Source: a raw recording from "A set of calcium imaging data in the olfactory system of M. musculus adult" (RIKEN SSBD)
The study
In vivo two-photon GCaMP imaging of the adult mouse olfactory system, from sensory neurons to mitral/tufted (M/T) cells, comparing activity during nasal airflow (natural breathing, artificial sniffing or continuous flow) and during odors at several dilutions.

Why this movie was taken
It is one trial of a series pairing benzaldehyde or valeraldehyde (1:100) with periodic or continuous airflow. This one is labelled benzaldehyde 1:100, continuous airflow; the odor itself may be pulsed. The signal is from M/T cells, inferred to be dendrites in glomeruli; the GCaMP variant is not recorded. Both panels show the same 509 x 24 µm strip, 0.66 µm per pixel. Top: fluorescence, lightly smoothed. Bottom: dF/F against the mean of 47-52 s, 4 µm blur: black no change, red +30%, yellow +80%, white +150% or more, blue -25%, cyan -50%. 207 frames, 0.106 s apart, each the mean of 3 scans, cover 47.0-68.8 s of a 76 s recording. Odor onset near 54 s is only inferred from other trials' signals; offset is unknown. No motion or bleaching correction; detector offset not subtracted.

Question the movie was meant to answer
Does M/T cell calcium change around odor delivery under continuous airflow, and if so where, when and in which direction?

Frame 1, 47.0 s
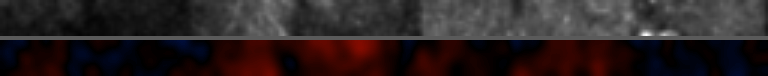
Mitral and tufted (M/T) cells are the olfactory bulb's output neurons. Each sends its apical dendritic tuft into one glomerulus, where axons of sensory neurons sharing one odorant receptor release glutamate onto it, while periglomerular and other local interneurons inhibit it. GCaMP therefore reports the balance of that drive as dendritic calcium: excitation raises it, and inhibition can lower it if the cells are already active. Airflow alone activates sensory neurons of many glomeruli and sets part of the bulb's resting activity [PMC13116878], so breathing normally gives M/T activity a rhythm. Continuous airflow should replace those pulses with steady drive, and the experiment asks what benzaldehyde does to that state.

The strip crosses several stretches of neuropil roughly 50 to 140 µm long, differing in resting fluorescence with fairly sharp borders, probably neighbouring glomeruli; brightness alone reflects expression and depth as much as activity. The cells are in their pre-odor state, close to uniform: calcium in the central stretches averages about 3–7% above the 47–52 s mean, reaching about 15% only in small patches, while both flanks lie within about 2% of it. One frame cannot separate weak ongoing activity from noise or slight tissue movement.

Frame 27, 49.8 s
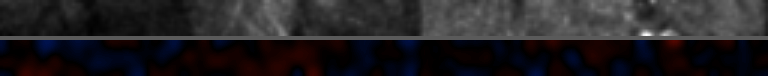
The M/T dendrites hold a steady pre-odor baseline, with no glomerulus making a lasting move up or down. The raised calcium in the central stretches at 47.0 s does not persist: the dim central stretch falls about 6% below its mean by 47.4 s and is up to 9% above it around 48.0–48.2 s. By 49.8 s every stretch averages within about 2% of its mean, in small mixed patches.

Some of these brief swings fill a stretch and stop near its borders, as expected if dendrites in one glomerulus share input and local inhibition, so weak spontaneous activity is possible. However, a drop within 0.4 s is fast for many GCaMPs, and small tissue movement or photon noise in dim neuropil could also cause it. No breathing-like rhythm shared across glomeruli is evident. In periodic-airflow trials of this same strip, the filament-containing stretch swings by about 15–19% either way every 0.6 s before odor; here it has no such cycle, so steady flow has removed that pulsed airflow drive. The remaining fluctuations set the floor an odor response must exceed.

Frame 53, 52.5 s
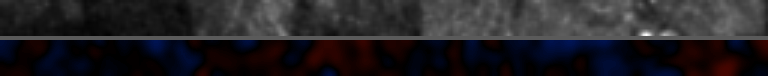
The M/T dendrites stay in their pre-odor state, and no glomerulus makes a clear move up or down. Small rises and dips, nearly all within about 7% of the mean, keep changing place: a dim flanking stretch looks slightly raised at 51.1 s and is back near its mean by 51.6 s, while the dim central stretch dips by about 4% and is slightly raised by 52.5 s. Whole-stretch swings are largest in the dim central and filament-containing stretches, with a standard deviation near 3%, and smaller, 1–2%, in the still dimmer flanks. Photon noise alone would do the opposite, so part of this fluctuation is probably weak spontaneous activity or local movement.

The brighter neuropil beside the dark gap with the two bright spots averages only about 2% below its mean from 51.6 to 52.5 s. Several stretches sit 1–3% lower now than at 47–48 s, so a slight settling of the whole baseline, through bleaching, focus drift or a small fall in tonic activity, explains this as well as local inhibition would. It gives no sign of an early odor effect.

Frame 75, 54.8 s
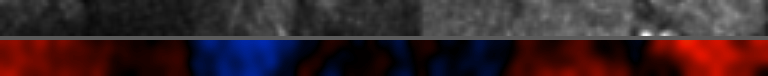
The first changes around odor delivery have begun, and they go in opposite directions in different glomeruli. M/T dendrites stay near baseline until about 54.5 s. Calcium then slips in the moderately bright, filament-containing stretch, reaching about 7% below its mean at 54.6 s and 10% at 54.8 s across roughly 70 µm. Calcium also rises between 54.6 and 54.8 s: by about 20% beyond the dark gap with the bright spots, where it starts first, by about 13% in the opposite dim flank and by 8% in the adjoining part of the bright neuropil. The stretches between barely change.

The fall largely respects the stretch's borders and its filaments stay in place, so a small loss of tonic activity fits better than sideways tissue movement. Inhibition from other glomeruli or reduced sensory firing could cause it. An airflow change as the odor valve switches is another candidate, because this stretch and the tissue beyond the gap are the two most strongly paced by airflow in periodic trials. The early rise beyond the gap recurs at onset with either odor under continuous flow, whereas a repeat benzaldehyde trial lacks the fall, so the fall is the less secure of the two.

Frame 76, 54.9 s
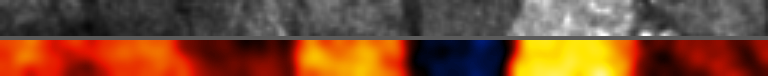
M/T dendrites in selected glomeruli are now strongly excited. Within about 0.1 s, calcium rises from baseline to nearly +60% in the dim central stretch and from about +8% to +80% in the neuropil bordering the dark gap. The opposite dim flank climbs to about +35–40%. A strip about 55 µm wide between the two strongest responders does not join in and slips to about 5% below its mean. This divides the apparently continuous bright neuropil into two functional territories, probably separate glomeruli. A synchronous sensory-neuron volley, amplified by shared excitation among M/T cells of each glomerulus, would explain the steep, border-limited rise; local inhibition could hold the strip down.

The filament-containing stretch reverses from −10% to about +12%, so any suppression there was brief. The region beyond the gap eases from about +20% to +15%, so its small response started first and is already fading as the others rise, an onset transient rather than a sustained drive. Benzaldehyde rather than airflow probably selects the strongest responder: the neuropil bordering the gap does not respond to valeraldehyde under the same flow.

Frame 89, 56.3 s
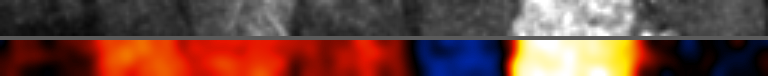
The odor response has become rhythmic, with each glomerulus keeping its own timing. M/T dendrites bordering the dark gap peak near +120–130% at 55.1, 55.7 and 56.3 s and fall to about +40–45% between peaks, a period of about 0.6 s. The dim central stretch reaches roughly +145% at 55.2 s, stays high at 55.4 s, falls to about +40% while its neighbour peaks at 55.7 s, and rebounds only to about +60% at 55.9 s, so its response shrinks sharply after the first cycle. Tissue movement is an unlikely main cause, because landmarks hold position. No such rhythm existed before the odor under this continuous flow, and 0.6 s is the artificial-sniff period used elsewhere in the series, so odor delivered in pulses is the most likely pacemaker; a bulb circuit oscillation is less likely. Timing differences probably reflect receptor affinity and local inhibition.

The filament stretch is now excited, around +30%. The dim flank divides in two: its outer part falls toward baseline while its inner part cycles between about +20% and +45%, so these are probably separate glomeruli. The strip between the strongest responders has sunk gradually to about −11%, which suggests inhibition building over the first second or lost sensory drive.

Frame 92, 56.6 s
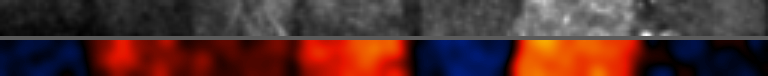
M/T dendrites are now in the falling phase of a cycle, but the glomeruli do not fall together. Calcium in the glomerulus bordering the dark gap drops from about +127% to +44% within 0.3 s, so its excitatory drive has probably weakened sharply since the 56.3 s peak, with GCaMP's own decay smoothing the fall. The inner dim flank and filament stretch turn down about 0.1 s later. The dim central stretch instead rises from about +22% to +42% by 56.5 s, then starts to slip.

That peak follows its neighbour's by about 0.2 s, as the 55.9 s rebound did, which suggests a shared rhythm with a repeatable lag. Later sensory input or release from local inhibition could cause the lag. Its crest is far below the first one at 55.2 s, which points to adaptation or growing inhibition.

The strip between them eases from about −11% at its neighbour's peak to −6% as the central stretch crests, then slips back to −8%. It therefore stays suppressed but may carry a small trace of the cycle. The outer dim flank dips to about −4%, bounded by its border and just outside its noise.

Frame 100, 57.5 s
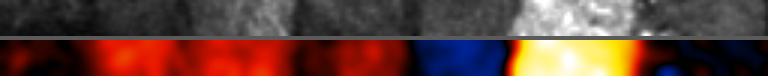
The M/T dendrites now lock into a repeating cycle of 0.60 s with fixed phases across glomeruli. Calcium beside the dark gap peaks near +115–125% at 56.9 and 57.5 s and falls to about +40% between, so excitation there adapts little. The inner dim flank and filament stretch crest with it or about one frame later, more weakly at about +35–40%. The dim central stretch is out of step: near +20% at 56.9 s, it crests near +35% at 57.2 s and is down to +15% at 57.5 s.

Its lag is about 0.2 s, a third of a cycle, so inhibition recruited by the early glomeruli could hold it down until it fades; late sensory input would look the same. The lag is not a fixed property of this glomerulus: with valeraldehyde, which drives it strongly and leaves the gap-side glomerulus silent, it trails the inner flank by only about 0.03 s. Both a weaker match to benzaldehyde and the strong neighbour's inhibition remain possible, although strong lateral inhibition usually comes from only a few glomeruli [PMC6367436]. Pulsed odor is the likeliest pacing.

The outer dim flank swings between about +7% and −6% in phase with the strong responder, so the same volleys reach it. The strip between the strongest onset responders swings slightly, from about −11% as the strong responder peaks to −6% as the central stretch crests, a weakly modulated suppression.

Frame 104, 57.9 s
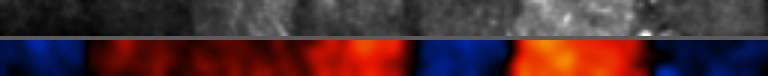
The M/T dendrites go through another falling phase, again in sequence across glomeruli. Calcium beside the dark gap drops from about +115% to +40%, mostly between 57.6 and 57.8 s, probably as its excitatory drive lapses. The inner dim flank and filament stretch crest at 57.6 s near +35%, then decline to about +10%, trailing the strong responder by up to one frame.

The dim central stretch climbs from about +15% to +26% by 57.7 s and stays there. Its rise is already under way at 57.6 s, while its strong neighbour is still near +115%. That favours later sensory input over simple release from the neighbour's inhibition, although GCaMP's slow decay could hide an earlier fall in firing.

The outer dim flank dips to about −7%, matching its earlier troughs. Tissue beyond the gap slips to about −6%, a small but clear step below its very quiet baseline. The strip between the two strongest onset responders eases to −7% as the central stretch crests and returns to −10%, still suppressed.

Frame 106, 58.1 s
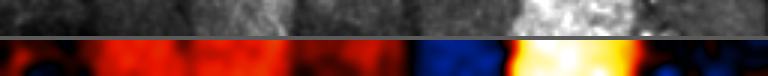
Rhythmic drive returns on schedule, about 0.6 s after the last peak, and the strongest glomerulus again leads. Calcium in its M/T dendrites beside the dark gap climbs from about +40% to +73% by 58.0 s and +123% by 58.1 s. The inner dim flank and filament stretch barely rise at first, then reach about +30%. This short lead, about 0.05 s averaged over the cycles so far, fits a shared sensory volley that recruits the strong glomerulus sooner, perhaps through higher-affinity receptors.

The dim central stretch falls from about +26% to +15%, starting as its neighbour begins to rise. Fresh inhibition could do this, but so could the end of its own later input. The outer dim flank recovers from its trough to about +6%.

The strip between them deepens slightly, from about −10% to −12%, as its neighbour surges, so the neighbour's light does not dominate its signal. Falling together with the central stretch, it fits a brief pulse of inhibition recruited by the early glomeruli on top of a lasting suppression, though its swing of a few percent is small.

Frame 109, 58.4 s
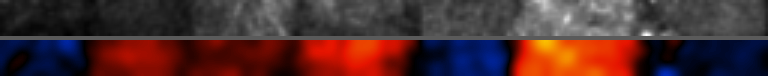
The M/T dendrites go through another staggered falling phase, and the late glomerulus rises as the early ones fall. Calcium beside the dark gap drops from about +123% to +101% by 58.2 s, then to +67% and +42%, as its excitatory drive probably lapses. The dim central stretch climbs from about +15% to +34% by 58.3 s and is already slipping, to +26%, by 58.4 s.

Its steepest rise coincides with its neighbour's steepest fall. This cycle therefore fits release from inhibition as well as later sensory input, and weakens my 57.9 s preference for the latter. Its successive crests since 56.5 s have been about +42, +35, +26 and +34%, so after the large early loss it keeps weakening only slightly and unevenly.

The inner dim flank crests near +36% at 58.2 s, while the filament stretch falls sooner and further, to about +10%, supporting separate glomeruli. The outer flank dips to about −4%, again near its trough. The strip between the strongest onset responders eases from −12% to −6% as the central stretch crests, then slips to −9%, still suppressed.

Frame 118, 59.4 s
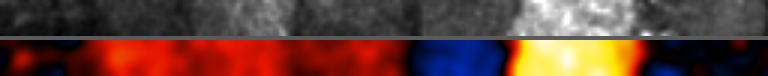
The M/T dendrites complete one more cycle and start the next, but the late glomerulus takes a weaker turn. Calcium beside the dark gap rises from about +40% to nearly +120% at 58.7 s, returns to +38% at 59.1 s, and is back above +100% by 59.3–59.4 s, so its rhythmic drive has adapted little. The inner dim flank and filament stretch again follow slightly later; the latter falls almost to baseline, about +5%, at 59.1–59.2 s.

The dim central stretch crested near +34% in the previous cycle, yet now reaches only about +21%, from 58.8 to 59.0 s, and is down to +12% by 59.2 s. Since the neighbour fell equally far, release from its inhibition alone does not predict this. A weaker late sensory input, or inhibition from elsewhere, fits better.

The outer flank still swings between about −8% and +6%, while the suppressed strip stays between about −10% and −13% and barely eases during this weak central crest.

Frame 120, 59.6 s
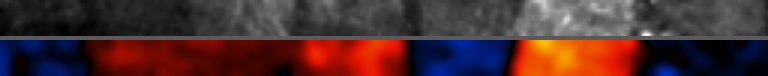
The late glomerulus rises again as excitation drops in the early ones. Calcium in M/T dendrites beside the dark gap falls from about +105% to +44% in 0.2 s, a decay time near 0.25 s. That is probably close to what a quick GCaMP variant allows, so firing there has likely dropped steeply or almost stopped rather than merely slowed.

The inner dim flank and filament stretch fall only a little at first, then drop more steeply to about +15% and +10%, again slightly later than the strong responder. The dim central stretch climbs from about +18% to +29% and slips to +26%, back near the usual size of its recent crests. The weak crest of the previous cycle was therefore a one-cycle lapse, and the late input or release from inhibition still operates.

The outer flank returns towards its trough, at about −5%, while the strip between the strongest onset responders eases to −8% and returns to about −10%, still suppressed.

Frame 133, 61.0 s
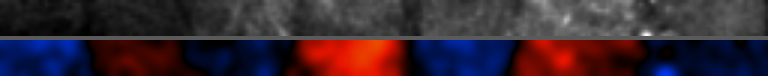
Excitation in the early glomeruli continues for two more cycles, then falls unusually far. Beside the dark gap, calcium in M/T dendrites reaches about +117% at 59.9 s and +108% at 60.5 s, with a usual trough near +37% between. That makes ten peaks, each 0.60 s after the last to within a few hundredths of a second, a regularity that fits machine-pulsed odor better than breathing. Calcium then drops through +50% to about +14% by 61.0 s, its lowest since the response began. The filament stretch also slips slightly below baseline, and the outer flank reaches −10%. At this point after a peak earlier cycles were only at their trough, so the next volley is not yet clearly late; but the deeper fall suggests that the drive has weakened, perhaps because odor is ending.

The dim central stretch crests only near +22% around 60.2 s, falls to +10%, then reaches nearly +30% at 60.9 s and stays there. Its persistence without a new surge next door fits each surge normally cutting it short through inhibition, though prolonged late input would also work. The suppressed strip stays around −10%, so its inhibition or reduced drive outlasts the early glomeruli's last volley.

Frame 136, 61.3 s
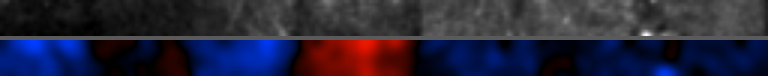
The early glomeruli have now lost their excitation altogether, and the volley due at about 61.15 s has not come. M/T dendrites beside the dark gap sink steadily from about +14% to slightly below baseline, about 0.75 s after their last peak, with no rebound. The inner dim flank also fades to baseline. After ten evenly spaced peaks, the end of odor delivery explains this best.

The filament stretch falls further, to about −14%, and the outer dim flank to the same level, so these cells have probably lost some tonic pre-odor activity, through inhibition or reduced sensory drive. The filament stretch made a similar dip, to −10%, at 54.8 s, just before strong excitation, so its dip alone need not mean the odor has ended.

The dim central stretch holds near +25% until 61.2 s and then drops to about +16% with no surge next door. Its decline therefore does not require fresh inhibition from that neighbour, which weakens my 61.0 s suggestion; its own late input may simply be ending. The suppressed strip eases slightly, to about −7%, within its usual range.

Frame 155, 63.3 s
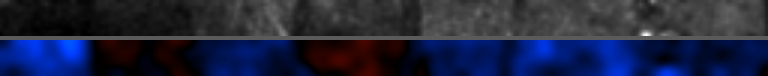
The rhythmic excitation has stopped: no volley reaches the early glomeruli for more than four former cycles, so the odor has almost certainly ended. M/T dendrites beside the dark gap do not simply return to rest. They slip about 9% below their mean by 61.6 s and reach roughly −13 to −16% by 63.3 s, so the strongest responder probably enters an after-suppression through lingering local inhibition, intrinsic hyperpolarization or reduced sensory drive. One of the two bright spots beside it has been fading, so local focus drift could add to this mild fall.

The dim central stretch settles near +10%, with a brief swell to +18% at 62.8 s, and is down to about +4% at 63.3 s. Its plateau is too long for ordinary GCaMP decay alone, so weak drive persists after the odor.

The filament stretch recovers partway, to about −7%, while the outer flank holds near −17%, beyond its earlier troughs. Bleaching is a poor explanation for the outer flank: it ends low after benzaldehyde in other trials of this strip too, but returns to baseline after valeraldehyde. After-effects therefore differ between glomeruli and odors. The formerly suppressed strip remains at about −5 to −8%, similar to the tissue beyond the gap.

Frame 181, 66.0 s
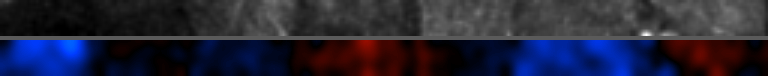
The strongest responder's low calcium persists while other glomeruli recover, so the bulb is settling unevenly. Beside the dark gap, M/T calcium stays about 11–16% below its mean through 66.0 s, and the outer flank stays near −17%. With sharp borders and the inner flank slightly above its mean, this is hard to blame on uniform bleaching. Lingering inhibition, intrinsic hyperpolarization or sensory neurons fatigued by strong odor drive could each explain it; local focus drift remains possible.

The strip suppressed during odor instead eases from about −8% to within a few percent of baseline, so it is distinct from the strong responder again, as expected if the odor-driven inhibition is lifting. The filament stretch recovers in step, to about −5% or better.

The dim central stretch does not fade steadily. It swells briefly to +22%, +19% and +13% at 63.8, 64.8 and 65.7 s and drops to about +3–8% between, so these spontaneous or residual events come about 1 s apart, slower than the odor-driven cycle. The animal's own breathing or a bulb rhythm could pace them, but they are few and weak. Tissue beyond the gap rises from about −6% to +5% from 65.7 s, more than its quiet pre-odor fluctuation; rebound activity or a focus shift could cause it.

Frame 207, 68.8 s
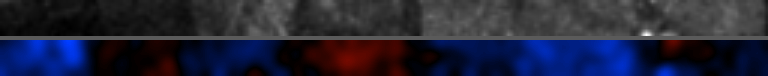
The M/T dendrites settle into a quiet but still uneven state, with no volley of the odor rhythm visible about 8 s after the last strong peak. The strongest responder, beside the dark gap, remains about 10–14% below its mean, easing only slightly, and the outer flank eases from about −17% to −15%. Lingering inhibition or reduced sensory drive could last this long. For the strong responder, drift or bleaching is also credible: in one valeraldehyde trial the same neuropil ends about 12% low without having been excited.

The dim central stretch wavers between about +1% and +14%, with slightly higher moments at 67.1 and 68.1 s. The filament stretch reaches baseline around 67 s, then slips back to about −5%, and the rise beyond the gap, up to +9% at 66.3 s, fades. The strip suppressed during odor stays about 4% low on average, so its recovery has stalled just short of baseline.

Overall, calcium does change after the inferred onset: rhythmic, glomerulus-specific excitation until about 60.5 s, a weakly modulated suppression in one strip, and lasting decreases afterwards. The even 0.60 s pacing, absent before and after, points to pulsed odor rather than breathing.

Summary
Mitral/tufted (M/T) dendrites in each glomerulus pool input from sensory neurons sharing one odorant receptor, while local interneurons inhibit them. GCaMP therefore reports the balance between drive and inhibition. From 47.0 to 54.5 s the dendrites hold a baseline with swings of a few percent and no airflow rhythm. At 54.6–54.8 s calcium slips about 10% in the filament-containing stretch and starts to rise elsewhere, first beyond the dark gap. By 54.9 s several glomeruli are strongly excited. A cycle of 0.60 s follows. The glomerulus beside the dark gap peaks ten times, from near +125% to about +110% at 60.5 s, with little adaptation, and weaker glomeruli trail it by about 0.05 s. The dim central stretch starts near +145%, adapts to crests of +20–40%, and lags by about 0.2 s. The strip between these two sinks over the first second to about −10%, easing slightly in each cycle. Excitation beside the gap is gone by 61.3 s. Calcium there then stays about 10–15% low, and in the outer dim flank about 15–18% low, to 68.8 s, while the central stretch remains weakly and unevenly raised.

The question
Largely answered. M/T calcium clearly changes just after the inferred odor onset, in both directions. Compared with the weak fluctuations at 47.0 s, 54.9 s shows excitation beside the dark gap, in the dim central stretch and in the dim flank, while the strip between the two strongest responders begins to fall. The frame at 58.1 s shows a rhythmic peak beside that decrease; 61.0 s shows the early glomeruli losing drive; 68.8 s shows lasting lower signal. The pattern is specific to benzaldehyde: valeraldehyde on the same strip and airflow leaves the gap-side glomerulus silent and drives the central stretch and inner flank far more. A repeat benzaldehyde trial shows the same excitation. Limits remain: odor timing is not recorded, there is no air-only trial, the strip's suppression is much weaker in the repeat, local focus drift could explain part of the late decreases, and the unsubtracted detector offset makes percentages approximate.

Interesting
1. Ten peaks come 0.60 s apart, within about 0.01–0.02 s, only while odor is present and with either odor. That is the artificial-sniff period used in the periodic trials, so pulsed odor delivery is very likely; breathing would be less regular. Record odor concentration at the nose and respiration together with calcium, and repeat with a steady odor.

2. The dim central glomerulus crests about 0.2 s, a third of a cycle, after its strong neighbour and outlasts it at 61.0 s. With valeraldehyde, where that neighbour is silent, the central glomerulus responds strongly and trails the inner flank by only about 0.03 s instead of 0.14 s. The lag therefore depends on the odor; a weaker receptor match or inhibition from the neighbour could cause it. I am confident of the lag, not of the mechanism. Image sensory-terminal glutamate release alongside M/T calcium, with and without local GABA blockade.

3. The outer dim flank is weakly excited by each pulse yet ends about 15–18% low. It does so in all three benzaldehyde trials examined (13–25% low) and in none of the three with valeraldehyde, so bleaching is unlikely and a lasting odor-specific loss of inhibition-sensitive or airflow-driven tonic activity is probable. The strong responder's similar fall is less secure, because its neuropil also drifts down in one valeraldehyde trial that never excited it. Compare blank trials and several dilutions, use a calcium-insensitive reference dye to detect drift, and image sensory terminals to see whether the loss is already present in the input.

